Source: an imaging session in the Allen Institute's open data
# A steady picture, a flickering cortex: visual cortex in a mouse that stops working

A mouse early in training watched motionless stripes and licked for water whenever they changed orientation. It did this well for 14 minutes. Then it largely gave up, and for the next 46 minutes the stripes went on changing in front of a mostly idle animal.

Its primary visual cortex went on seeing them, but in a different way. Every three seconds or so during rest, neurons throughout the imaged column dropped out of steady activity and pulsed together at 3.7 cycles per second. These bouts roughly halved the response to the stripes, and between bouts the response returned. The rhythm needed more than an idle mouse: when the screen went blank, it all but vanished. Yet it does not explain the mouse's failures, because ignored changes evoked about as strong a first response as answered ones.

## The circuit and the experiment

Primary visual cortex (V1) receives the retinal image through the thalamus. That input arrives mainly in layer 4 and the lower part of layer 3, and spreads to the layers above and below. Many V1 neurons prefer edges of one orientation. How strongly they respond also depends on whether the animal is resting, alert or running.

This seven-month-old male mouse carried a fast calcium indicator, concentrated in the cell bodies of both excitatory and inhibitory neurons. The two classes cannot be told apart here. A two-photon microscope followed 3,885 neurons in eight planes, from 47 to 320 µm deep, in a column 400 µm wide, about 9.5 times a second. Activity is given as the percentage change in fluorescence (ΔF/F), an indirect measure of firing, here compressed by a large background.

The mouse was head-fixed on a running disc. For an hour, one of four stationary gratings was always on the screen, typically for about 9 seconds, and was then replaced by one at right angles. The gratings formed two pairs of twins, 0° with 180° and 90° with 270°. Twins share an orientation and presumably differ in where their light and dark bars fall. Five minutes of blank screen and ten repeats of a 30-second film followed.

In the first 14 minutes the mouse answered 67 of 81 changes (83%), with a median delay of 0.42 seconds. Chance licking would have earned about 9%. Afterwards it answered 13 of 239 (5%). These counts leave out 24 changes that came with free water. The idle mouse mostly sat still, but about once a minute it ran briefly and licked. All measurements below come from this one session.

## 1. The idle cortex pulses, provided there is something to see

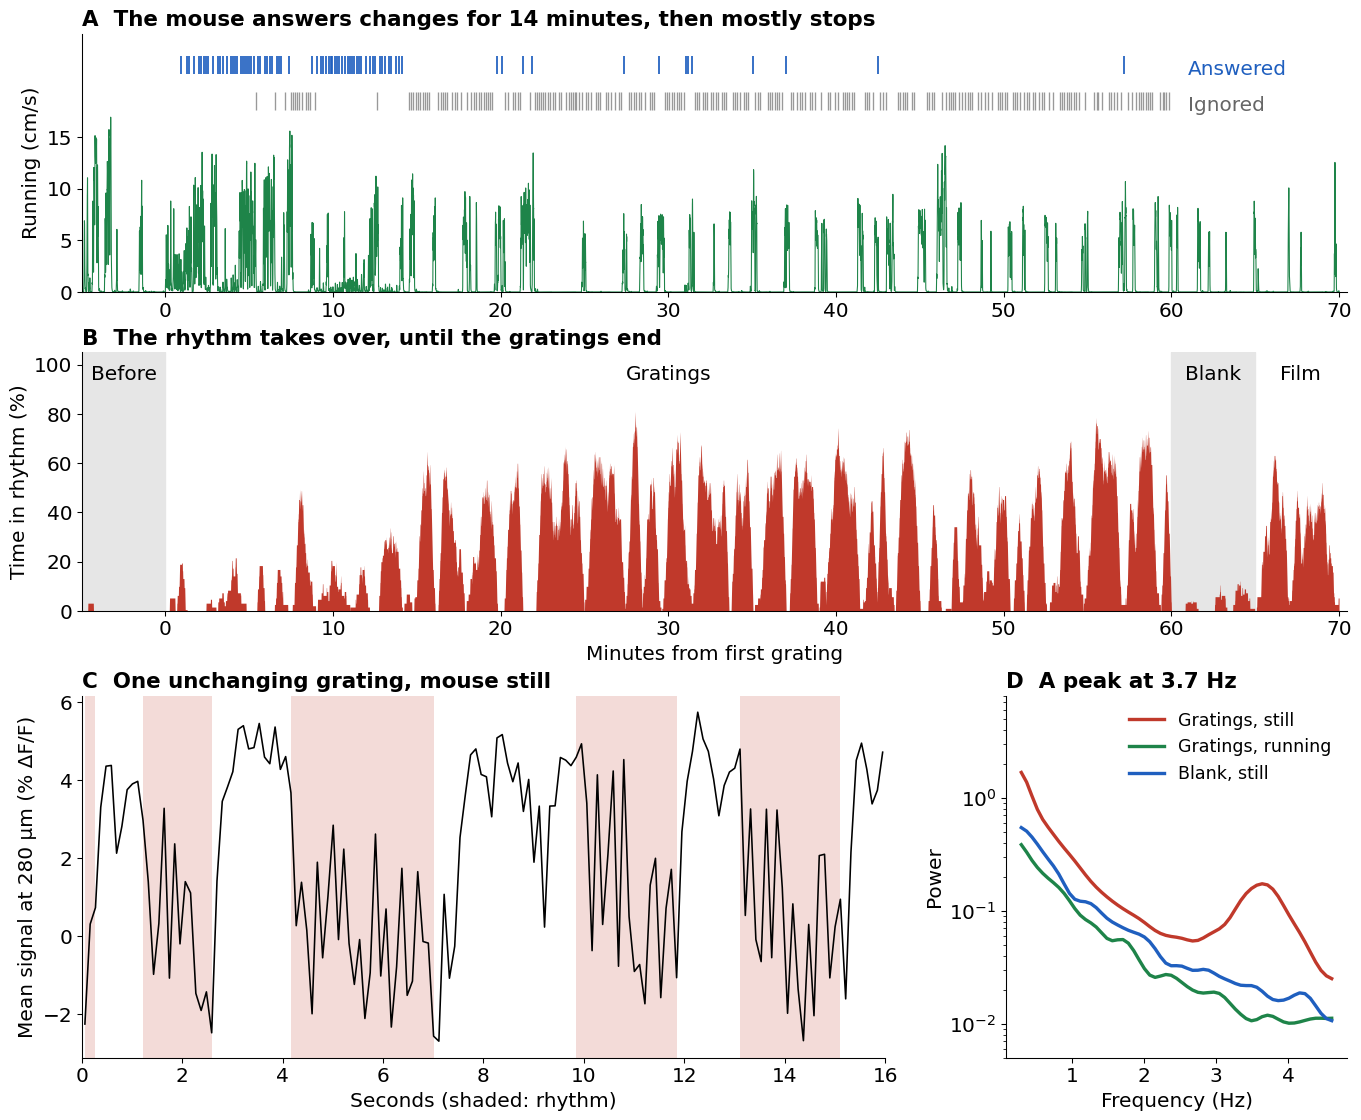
After the mouse stopped working, the population passed through 578 bouts of rhythm. A typical bout lasted 1.4 seconds, about five beats, and bouts began a median of 3.2 seconds apart. Each was a fall in overall activity punctuated by brief shared peaks (panel C). They recurred throughout an unchanging grating, so they were not simply ringing set off by a change.

Counting as rhythm any pulsing stronger than 99% of that seen during running, bouts filled 43% of the idle mouse's still time. They filled 18% of still time while it was working. Stricter or looser criteria shift these figures but preserve the difference. The rhythm crept in after each run, occupying 8% of the first six seconds of rest and 53% of the time beyond 20 seconds. This slow build-up accounts for most of the difference, because the working mouse seldom went six seconds without running or licking. The rhythm also surged during a brief lapse in performance around the eighth minute, and receded when the mouse resumed.

Most neurons took part. The beat was detectable in 89% of them, or 56% after the glow of surrounding tissue was subtracted in full. Movement of the brain is an unlikely source. It should brighten some cells and dim others, whereas 99% of the participating neurons peaked within an eighth of a cycle of the common beat, with the disc motionless.

The surprise came when the gratings ended. Rhythm filled 54% of still time in the last five minutes of gratings and 3–5% on the blank screen that followed. Even after more than 20 seconds of rest it stayed below 10%. With the film, pulsing returned to 32%, though at a less sharply defined frequency. The switch to a blank screen may have roused the mouse, but it ran less then than before.

A 3–5 Hz rhythm is known from electrical recordings in mouse V1. Visual stimuli can evoke it, at high as well as low arousal, and it reduces neurons' responsiveness (Einstein and colleagues, 2017). It has been tied to the loop between thalamus and cortex (Nestvogel and McCormick, 2022), and familiar stimuli promote a similar oscillation (Gao and colleagues, 2021). A plausible reading of this session is that prolonged stillness leaves the loop prone to oscillate and sustained visual drive tips it over. The thalamus was not recorded, and a rhythm too weak to make cells fire would have gone unseen.

## 2. Four gratings recruit four groups of neurons

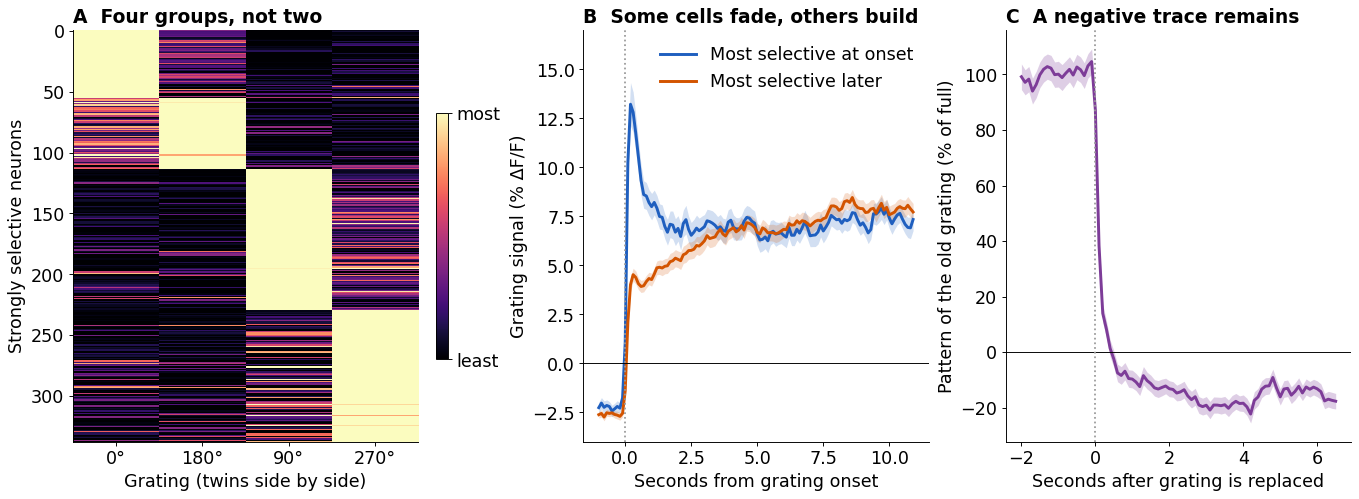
The task required only that the mouse notice a change of orientation, but V1 drew finer distinctions. Between two and six seconds after a change, 62% of neurons distinguished among the gratings, against 0.1% with the grating labels shuffled. Most did so weakly. In about one neuron in ten, grating identity explained more than a quarter of the variation from one presentation to the next.

These strongly selective neurons formed four groups, one for each grating (panel A, which shows presentations not used to choose the cells). Measured against the gratings at right angles, a typical cell gave its favourite's twin only 22% of its best response, although one in four gave it more than half. The population's activity told twins apart on 96–97% of presentations.

This is the expected behaviour of simple cells, whose receptive fields have separate zones for light and dark. Shifting the bars can turn an ideal stimulus into a poor one without altering its orientation. Consistent with this, neurons on one side of the column leaned slightly towards 90° and those on the other towards 270°, as they might if they viewed different bars. The other pair of twins showed little such order. The sustained activity therefore seems to describe the particular pattern of light on the retina, as well as its orientation.

## 3. The response persists, changes shape and leaves a negative trace

Sensory neurons are generally expected to tire of a constant stimulus. These groups stayed active for as long as their grating remained (panel B). A convenient measure is the grating signal: the activity of the group that prefers the current grating, minus that of the other three groups. In about 90 long presentations, cells with a clear, lasting favourite gave 6.5% ΔF/F between 1.5 and 5 seconds and about 8% at 10 seconds. This late growth belonged mainly to the resting mouse; during running the signal was high and flat. There was no decline over the hour either.

Those cells were picked for their sustained activity, however. The 70 or so neurons most selective in the first half second did fade, from about 12% to 7% within two seconds, and then held steady. Across all neurons, the difference between twins settled at about four-fifths of its initial peak, but a changed mix of cells carried it: the early and late patterns had a correlation of only 0.5. Fading and building responses are known to coexist in V1, controlled by different inhibitory neurons (Heintz and colleagues, 2022).

Adaptation also outlasted the grating. Within about half a second of a grating's replacement, the pattern that distinguished it from its twin disappeared and then reversed (panel C). From two to six seconds later, the reversed pattern stood at 16 ± 2% of the original's strength (mean and standard error). Four to six seconds into a new grating, the population still revealed which twin had preceded it on 80% of presentations, where chance is 50%. Lingering calcium cannot account for the reversal, because it would leave a positive trace.

The trace resembles a negative afterimage, and could arise in the retina, the thalamus or the cortex. Why so much of the response holds up is open. Small eye movements may keep refreshing the input, or inhibition may weaken along with excitation.

## 4. Rhythm halves the signal and running nearly doubles it

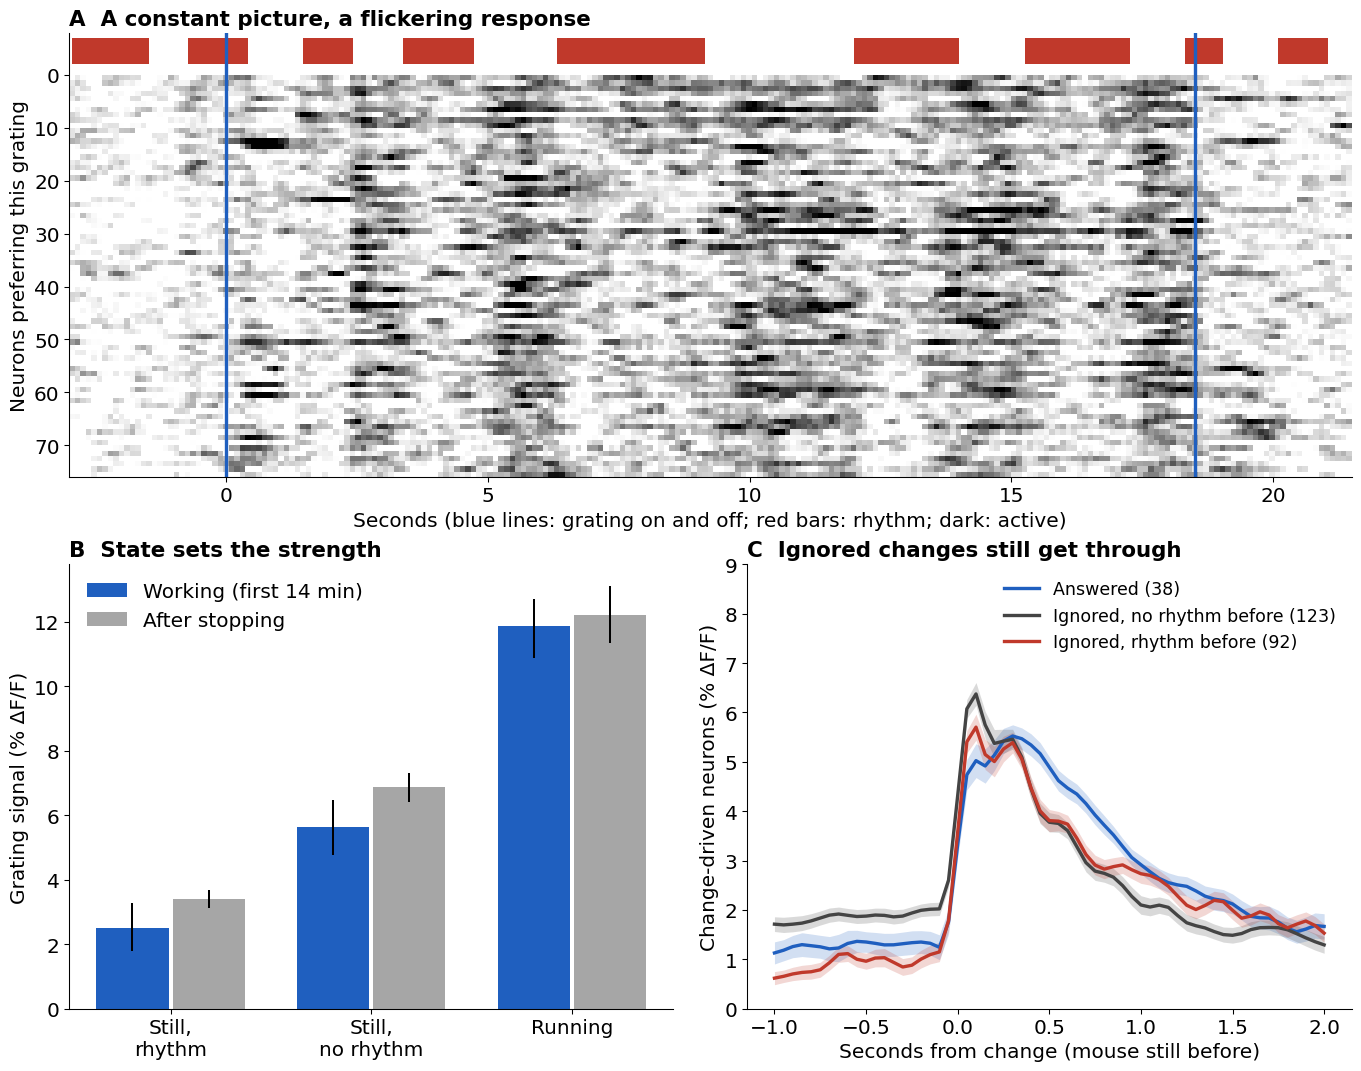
A constant grating did not produce a constant response. The neurons that preferred it dimmed together when a bout began and recovered when it ended (panel A). The grating signal averaged 3.3% ΔF/F during rhythm, 6.5% during rest without rhythm, and 12.1% during running. Rhythm lowered it in 196 of the 210 presentations that contained both resting states. The bouts were identified in one set of neurons and the signal measured in another, and the ratios survived full subtraction of the surrounding glow.

Running acted more like a switch than a speedometer. The signal was 11.6% at a slow walk of 2–4 cm/s and about 12% above 7 cm/s. It was no stronger while the mouse was working (panel B). During running, the signal was 11.9% in the working period and 12.2% afterwards, though the later runs also involved licking. At rest it was slightly larger after the mouse gave up.

The weakened signal was still legible. From a third of a second of activity in about 2,600 neurons, the grating could be identified 97% of the time during rhythm, 95% during other rest and 98% during running. For so coarse a distinction, the population has signal to spare.

Neurons also varied together more in the idle, still mouse. With the effect of the grating removed, pairs in different planes had a mean correlation of 0.067, against 0.026 during running and 0.027 on the blank screen. Full subtraction of the surrounding glow cut all three to about a third. The bouts explain only part of the excess, since the correlation remained about 0.05 between them. Members of the same group were more closely coupled than members of different groups, both at rest (0.16 against 0.07) and during running (0.07 against 0.01).

That running strengthens visual responses is well established. It involves cortical inhibitory circuits (Pakan and colleagues, 2016) and is already present in the thalamus (Aydın and colleagues, 2018). Here the same picture evoked a three- to fourfold range of response, and about half of that range, as a ratio, lay within what looks from outside like one state: sitting still. The likely mechanism is a shared change in gain, although running altered the pattern of active cells somewhat too. Shifts of gaze or pupil size could contribute to that.

## 5. Ignored changes still reach the cortex

A change of grating evoked a fast burst in 21% of neurons. If the mouse failed because V1 had stopped registering changes, this burst should have collapsed on ignored trials. It did not (panel C). With the mouse still beforehand, the most reliably driven neurons rose by 3.2% ΔF/F on 38 answered changes and 3.8% on 215 ignored ones. The burst grew from 2.9% to 4.3% over the hour, and ignored changes came later. Allowing for that, their burst was about a sixth smaller, a difference within chance. The first 0.15 seconds of the response identified which twin had appeared on 96% of answered and 95% of ignored changes.

The responses then parted. Between 0.4 and 1 second, the same neurons stood 3.1% above baseline on answered changes and 1.7% on ignored ones. By then the mouse was licking, so the extra activity may be a consequence of answering.

Even the rhythm did little to block the burst. Changes that followed a bout evoked a rise of 4.0%, against 3.7% for other ignored changes. Starting from a lower baseline, the burst peaked just 12% lower.

The rhythm did mark a mouse unlikely to respond. It preceded 2 of the 38 answered changes and 92 of the 215 ignored ones. But most of that association reflects time in the session: the idle mouse also ignored 119 of 123 changes that arrived during rest without rhythm.

The probable explanation is that an abrupt change sends a volley through the thalamus strong enough to override the cortex's current state. The failure to act would then lie beyond these layers of V1, in motivation or in the link from seeing to licking. The rhythm looks like a companion of idleness rather than its cause, although it might matter for fainter stimuli.

## 6. The deeper neurons follow state most widely

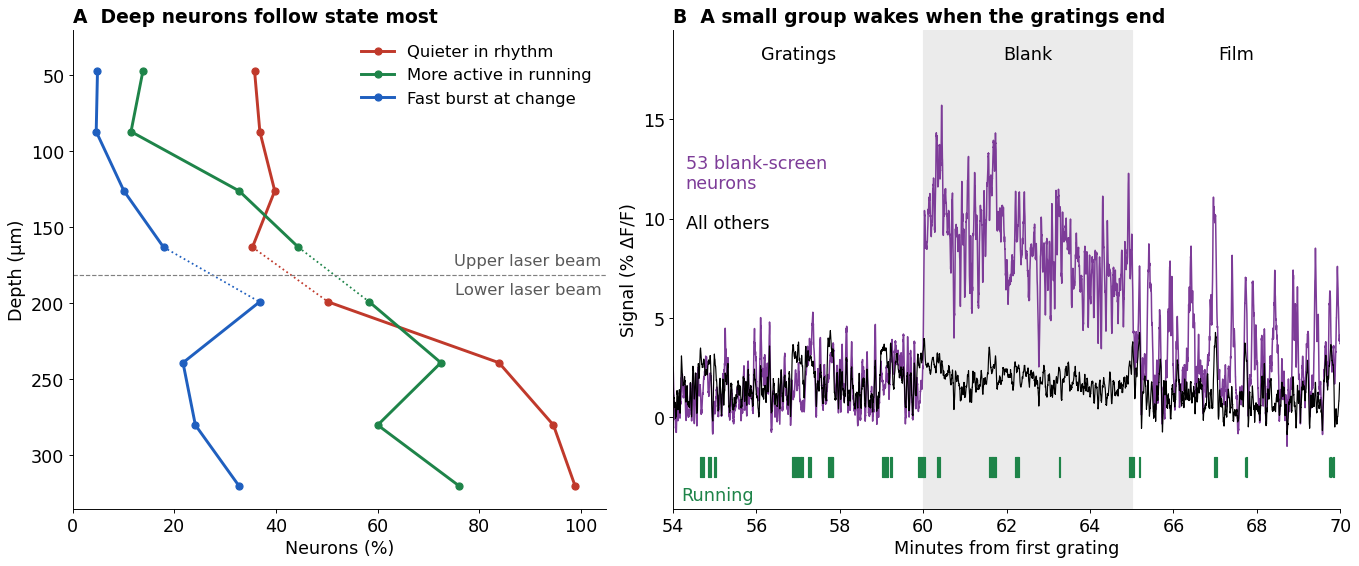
The column did not move uniformly (panel A). Rhythm reliably lowered activity in 39% of neurons at 87–163 µm and in 91% at 239–320 µm. Only 3% of all neurons became more active. Running raised activity in 29% of the upper neurons and 70% of the deep ones. Full subtraction of the surrounding glow reduced these fractions but kept the gradient, leaving 21% against 69% for the rhythm. The sparse cells at 47 µm, presumably inhibitory neurons of layer 1, were divided over running: 14% rose and 21% fell.

Visual responses were also more common at depth. A fast burst appeared in 16% of neurons at 163 µm, 36% at 199 µm and 22–34% below that. The film reliably drove 41–54% of neurons at 87–163 µm and 78–87% from 199 µm down. This step may be partly instrumental. Separate laser beams imaged the upper and lower four planes, and it falls exactly between them, where even the pulsing of the surrounding glow more than doubled.

The gradients with state appeared within single beams too. Rhythm quietened 50% of neurons at 199 µm and 99% at 320 µm; running roused 11% at 87 µm and 44% at 163 µm. If both effects arrive partly through the thalamus, neurons nearest its input should feel them most, though the layers were not confirmed anatomically. However, the few strongly selective neurons near the surface were scaled by state about as much as deep ones. The gradient may chiefly reflect how many neurons the gratings keep active at each depth.

## 7. A small group wakes when the gratings end

On the blank screen, about 200 neurons (5%) raised their resting activity by more than 3% ΔF/F. Most were deep cells that running had also roused during gratings, so they may simply follow cortical state.

The 53 neurons (1.4%) most specific to the blank screen switched on within about a second and stayed on for five minutes (panel B). Their resting activity rose from about 2% to 8% ΔF/F, declined only slowly, and dropped when the film began. Running on the blank screen lifted them to about 11%. They lay at all depths, with a possible excess in the shallowest plane (4 of about 120 neurons, against 1.3% elsewhere).

They resemble VIP interneurons, a class of inhibitory cell that is active during running and suppressed by high-contrast gratings (Millman and colleagues, 2020). That identity is a guess. One observation also argues against a simple preference for blank screens: the same cells were quiet, at about 2%, in the five minutes before the task, when the screen was presumably blank too. Their activity may be a long rebound from an hour of suppression. The transition happened only once, and the earlier display was not logged, so a difference between the two screens cannot be excluded.

## What the session adds up to

In this mouse, V1 carried two signals with different rules. A brief burst announced each change in much the same way whether or not the animal answered. A sustained pattern described the current picture, with a strength that depended heavily on the state of the moment. Both survived the mouse's giving up. What changed most was how long it sat still, and with that how often the sustained signal was interrupted.

One session cannot say whether the rhythm grows with training, or separate satiety from drowsiness and growing familiarity with the gratings. Without measurements of the eye, arousal is inferred only from running and licking. The session does show that a still mouse facing a still image can have a visual cortex that changes state every second or two.

